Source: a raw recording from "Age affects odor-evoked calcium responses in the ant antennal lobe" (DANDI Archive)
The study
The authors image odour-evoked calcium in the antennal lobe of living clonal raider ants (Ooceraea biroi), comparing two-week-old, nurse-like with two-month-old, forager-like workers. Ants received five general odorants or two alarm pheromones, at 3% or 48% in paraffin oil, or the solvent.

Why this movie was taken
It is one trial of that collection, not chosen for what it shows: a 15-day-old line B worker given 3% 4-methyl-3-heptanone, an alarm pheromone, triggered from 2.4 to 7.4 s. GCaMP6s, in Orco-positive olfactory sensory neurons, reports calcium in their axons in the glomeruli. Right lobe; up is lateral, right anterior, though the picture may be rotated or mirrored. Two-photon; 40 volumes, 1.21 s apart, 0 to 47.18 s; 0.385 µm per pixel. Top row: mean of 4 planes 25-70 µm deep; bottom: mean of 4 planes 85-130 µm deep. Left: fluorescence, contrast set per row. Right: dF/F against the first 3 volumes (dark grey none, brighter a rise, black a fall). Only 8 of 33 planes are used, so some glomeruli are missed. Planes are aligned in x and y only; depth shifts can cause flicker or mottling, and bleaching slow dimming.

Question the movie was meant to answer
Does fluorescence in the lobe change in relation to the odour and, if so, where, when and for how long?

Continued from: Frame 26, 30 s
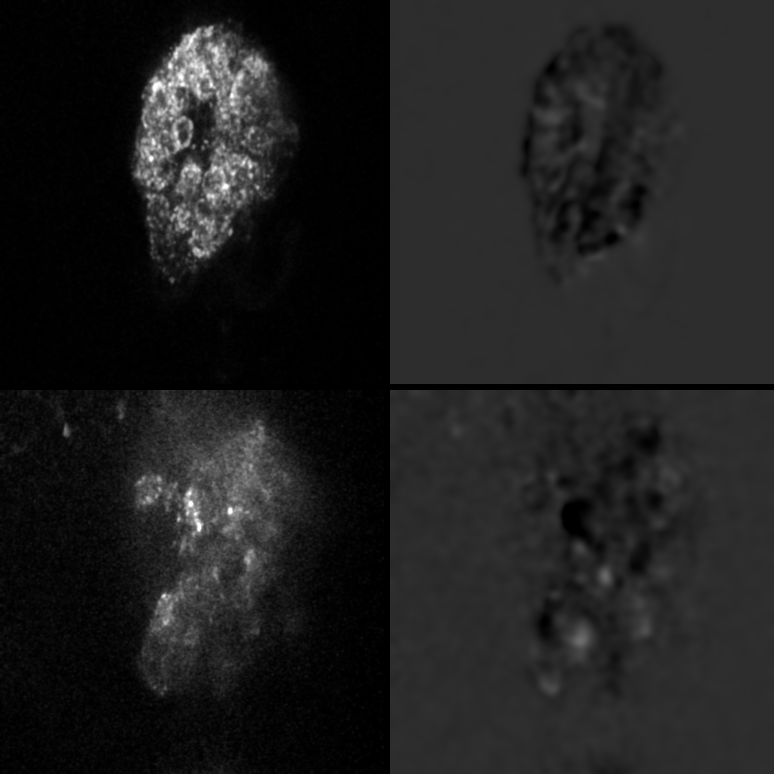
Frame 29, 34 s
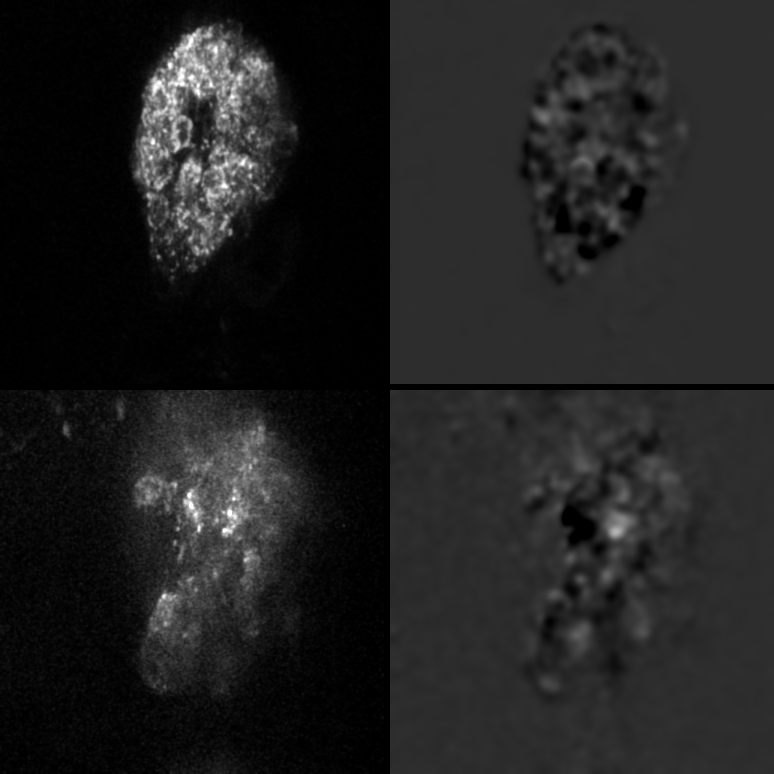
The lobe's sensory terminals move back into their displaced state about 25 to 27 s after the odour ended, again without renewed odour drive. The tissue holds its returned position at 31 s, with the candidate cluster slightly below baseline. The cluster rises modestly at 33 s and strongly at 34 s as its one bright point becomes a group, while the shallow glomeruli regain deep, spotty falls in many of the same places. This is the second such return, after the one at 17 s, and it takes two volumes. Coupling across depths again favours terminals re-entering the imaged planes over one glomerulus firing spontaneously.

The anterior medial patch peaks at 33 s and weakens at 34 s, so it still follows its own course. The posterior patch stays at about 20 to 25% across the whole move, while the candidate swings by some 60 points. That independence keeps slowly clearing calcium the better explanation for the posterior patch. The small spot beyond the candidate cluster also persists.

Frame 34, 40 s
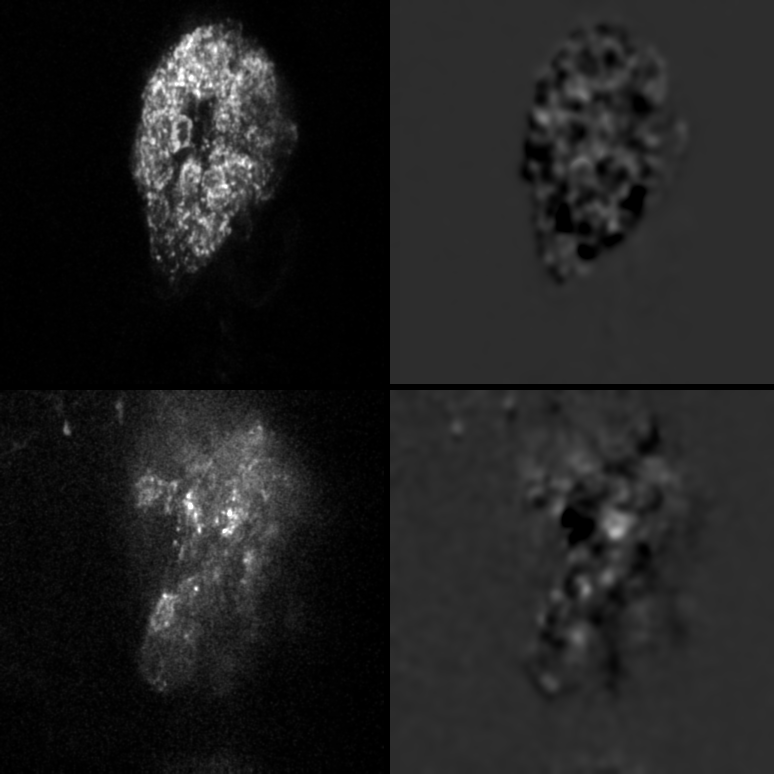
The lobe's sensory terminals stay in the displaced state 27 to 33 s after the odour ended, and parts of the deep tissue keep creeping. The candidate cluster stays strongly raised throughout, near its strongest around 35 s, with the brightest cluster beside it still far below baseline. The shallow glomeruli's falls deepen by 35 s and then hold their places; at 40 s they and the candidate both ease a little, again together.

The anterior medial patch now fades over several volumes and is almost gone by 40 s. That pace alone could suit calcium clearance, but other places change with it: the lateral-anterior tip of the deep lobe darkens, a small structure outside the lobe brightens, and a crescent with a dark core grows between the candidate cluster and the posterior medial patch. There, haze resolves into separate bright points, so terminals have probably come into the imaged planes, though local calcium is not excluded.

The posterior medial patch persists at about 25%, under half its peak, as the tail of a slowly clearing odour response could. Nothing suggests renewed odour drive.

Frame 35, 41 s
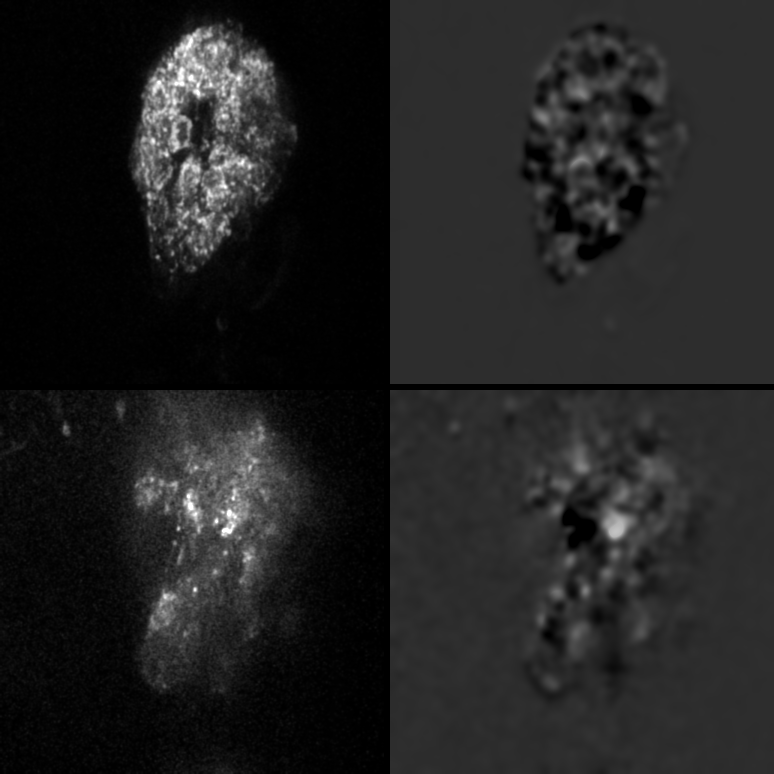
The lobe's sensory terminals stay displaced about 34 s after the odour ended, and the deep tissue deforms a little further with no sign of renewed odour drive. The candidate cluster brightens again as its terminals fill out, while the brightest cluster beside it remains far below baseline. A narrow streak appears lateral to that brightest cluster, and the dark notch at the lateral-anterior tip softens.

The crescent between the candidate cluster and the posterior medial patch splits into separate spots around its dark core. Calcium rising or clearing in one glomerulus would not normally redraw its shape within 1.2 s, so this supports terminals crossing the imaged planes there.

A weak, curved rise returns near the anterior medial patch, while the posterior patch eases slightly, to about 20%, and the medial-posterior edge patch barely changes. The shallow pattern changes little, so this step is mostly deep and uneven. Local spontaneous calcium, especially in the candidate cluster, is not excluded.

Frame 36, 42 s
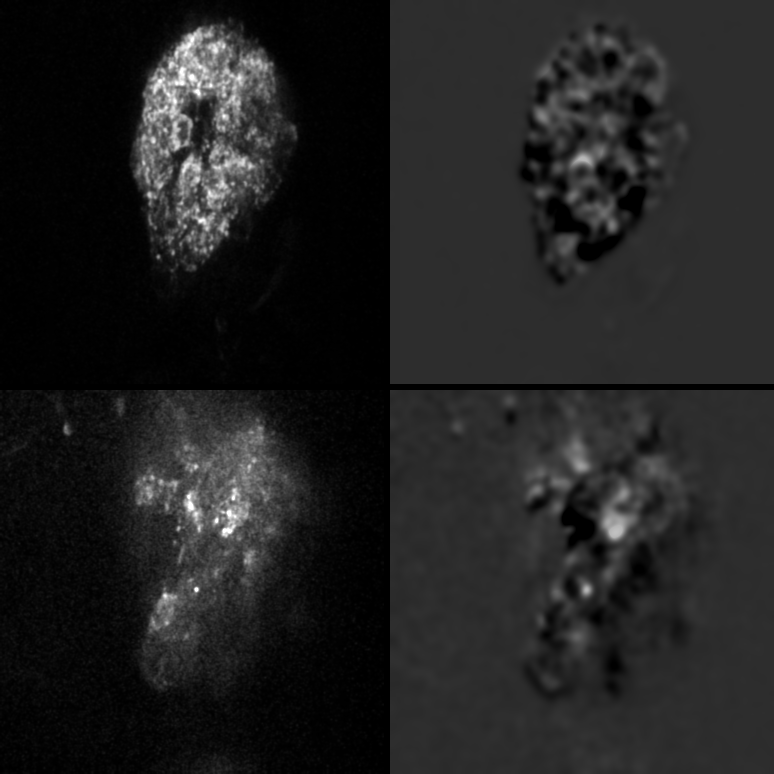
The lobe's sensory terminals shift as tissue again about 35 s after the odour ended, and the direction of movement shows once more. The lateral-posterior glomerulus, the medial-posterior edge and a small structure outside the lobe are each brighter on their lateral side and darker on their medial side. This is the signature of lateral displacement seen at 19 s, again about 0.6 µm for the glomerulus, and calcium confined to glomeruli would not produce it outside the lobe.

In the same volume the curved rise near the anterior medial patch vanishes and the terminals lateral to it fall well below baseline, matching several earlier disappearances of that patch. The candidate cluster stays strongly raised and spreads toward lateral, the streak beside the brightest cluster broadens, and one spot of the split crescent sharpens into a single bright point, probably terminals entering the imaged planes. The posterior medial patch holds near 20% through the shift. Spontaneous calcium could add to the candidate's rise, but nothing suggests renewed odour drive.

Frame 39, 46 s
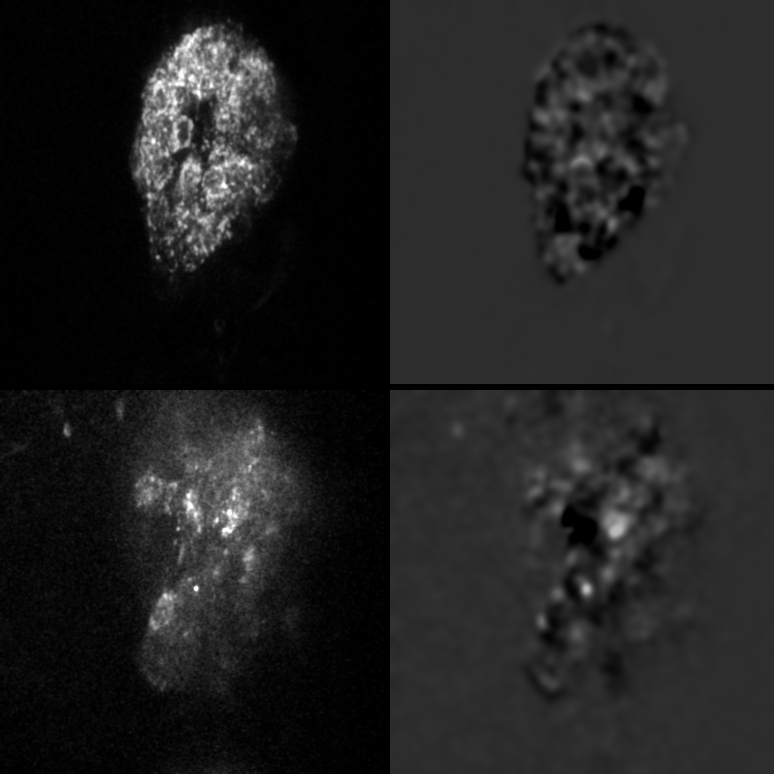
The lobe's sensory terminals ease partway back from the displaced state about 36 to 39 s after the odour ended, again without renewed odour drive. By 44 s the bright-dark pairing on the small structure outside the lobe has almost gone and the one on the lateral-posterior glomerulus has weakened, as expected if the lateral shift at 42 s relaxes. The streak beside the brightest cluster fades, and by 46 s the shallow glomeruli's deep falls have shrunk and softened.

The candidate cluster weakens at 45 s and partly recovers at 46 s, and the brightest cluster stays far below baseline, so this return is less complete than the one at 30 s. The anterior medial patch reappears in one volume at 44 s as the lateral shift relaxes, then fades to faint by 46 s, consistent with terminals crossing the imaged planes.

The posterior medial patch has declined to about 17%, about a third of its peak, and never shows the candidate's swings; slow clearance of odour-evoked calcium remains the likeliest reason. The single bright point beyond the candidate persists, but it appeared long after the odour and is probably displaced tissue.

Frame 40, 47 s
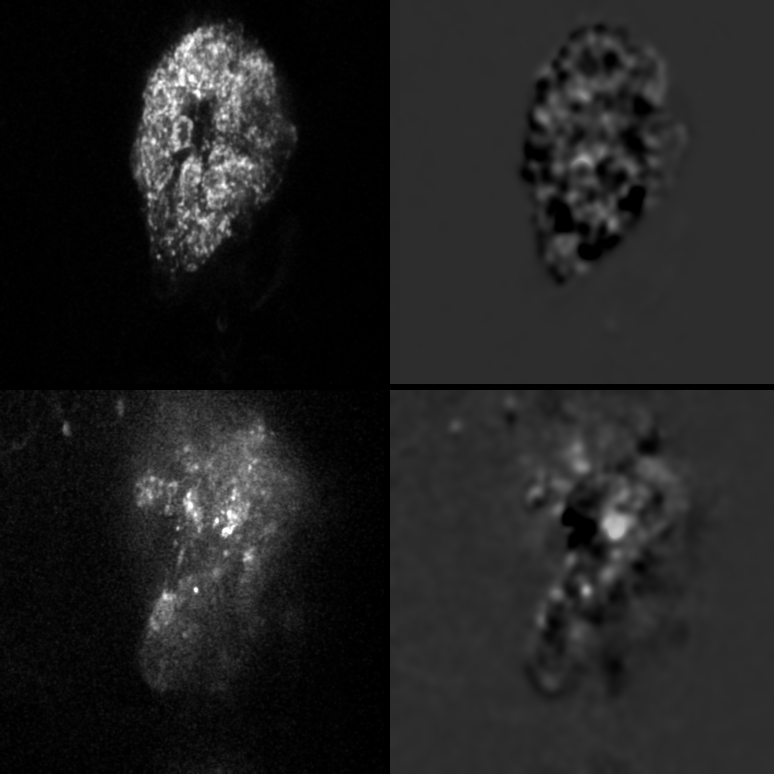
The lobe's sensory terminals move back toward the displaced state about 40 s after the odour ended, so the partial return at 46 s did not last. The candidate cluster brightens and fills out within one volume, while the shallow glomeruli's falls deepen slightly. A small structure outside the lobe and the lateral-posterior glomerulus again become brighter laterally and darker medially, the lateral-shift signature seen at 19 and 42 s. The anterior medial patch disappears with it, as it did then. The posterior medial patch and the single bright point dim only slightly, and the medial-posterior compartment loses signal along its core.

Across the trial, one small deep site behaves like an odour response. The posterior medial patch was flat before the odour, began to rise within the first volume after the trigger, peaked at about 55% some 2 s after offset, and has decayed slowly to about 15%, largely regardless of tissue position. The medial-posterior edge patch follows a weaker, similar course. The candidate cluster was rising before the odour and its later swings follow the tissue, so it is probably displacement. Movement keeps all of this short of certain, and responses outside the sampled planes could have been missed.

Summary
Orco-positive sensory neurons carry odour signals from the antenna to glomeruli in the antennal lobe, where spikes admit calcium into their terminals and GCaMP6s brightens. Here one small patch of terminals, deep in the posterior medial lobe, behaves like an odour response. It was flat before the odour (2.4 to 7.4 s), reached about 5% at 3.6 s and 16% at 5 s, peaked at about 55% near 10 s, and declined slowly to about 15% by 47 s. A weaker patch at the medial-posterior edge followed from 6 s and peaked at about 30% near 11 s. Most other changes are better explained by tissue displacement. A brighter-looking cluster just anterior to the brightest deep one was already climbing before the odour, reached almost 40% at 5 s, and later swung between baseline and 80%. It collapsed together with the shallow glomeruli's spotty falls at 15 and 30 s and returned with them by 17 and 34 s. Paired lateral rises and medial falls, even outside the lobe, marked lateral shifts of about 0.6 µm, clearest at 19 and 42 s.

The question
Yes, probably, but sparsely. The posterior medial patch changes in relation to the odour: it starts within about 1 to 2 s of the trigger, keeps rising through the odour, crests about 2 s after offset and outlasts it by tens of seconds. It stayed about 40% and 24% above baseline at 15 and 30 s, when the shallow lobe had nearly regained its starting position, so displacement alone explains it poorly. Other recordings agree: in another trial of this ant with the same odour and dose, a stronger rise peaks within about 5 µm of this patch, and another young ant given it shows a similar slow rise in the same part of the lobe. The cluster beside the brightest one is not a convincing response, because it tracks tissue position. The shallow planes show no clear response. Without a solvent trial here, and with depth movement and missing planes, the size and true duration remain uncertain.

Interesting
1. The response rises slowly and outlasts the odour. Lingering odour, prolonged firing and slow calcium or GCaMP6s clearance could all contribute; in Camponotus, projection neurons often return to baseline only several seconds after offset (PMC2841603). In this ant 3-hexanone, a general odorant, also brightens this region, so it may not be selective for the alarm pheromone. Both odours in one session, with all 33 planes tracked, would show whether the glomeruli are the same.

2. The lobe repeatedly leaves and regains similar positions, with uneven local deformation. Muscle contraction or posture changes could drive this, and the alarm pheromone, which unsettles these ants (PMC9941220), might provoke them. Movement is likely; its cause is unknown, and drift preceded the odour. Filming the body during odour and solvent trials, with a calcium-insensitive second fluorophore, would test it.

3. Several glomeruli, such as one beside the shallow dark core, have bright rims and dim centres. Sensory axons may end mainly in an outer shell, leaving the centre to other neurons. I am moderately confident of the ring, less of its meaning. Co-staining sensory axons, projection neurons and synapses would test it.

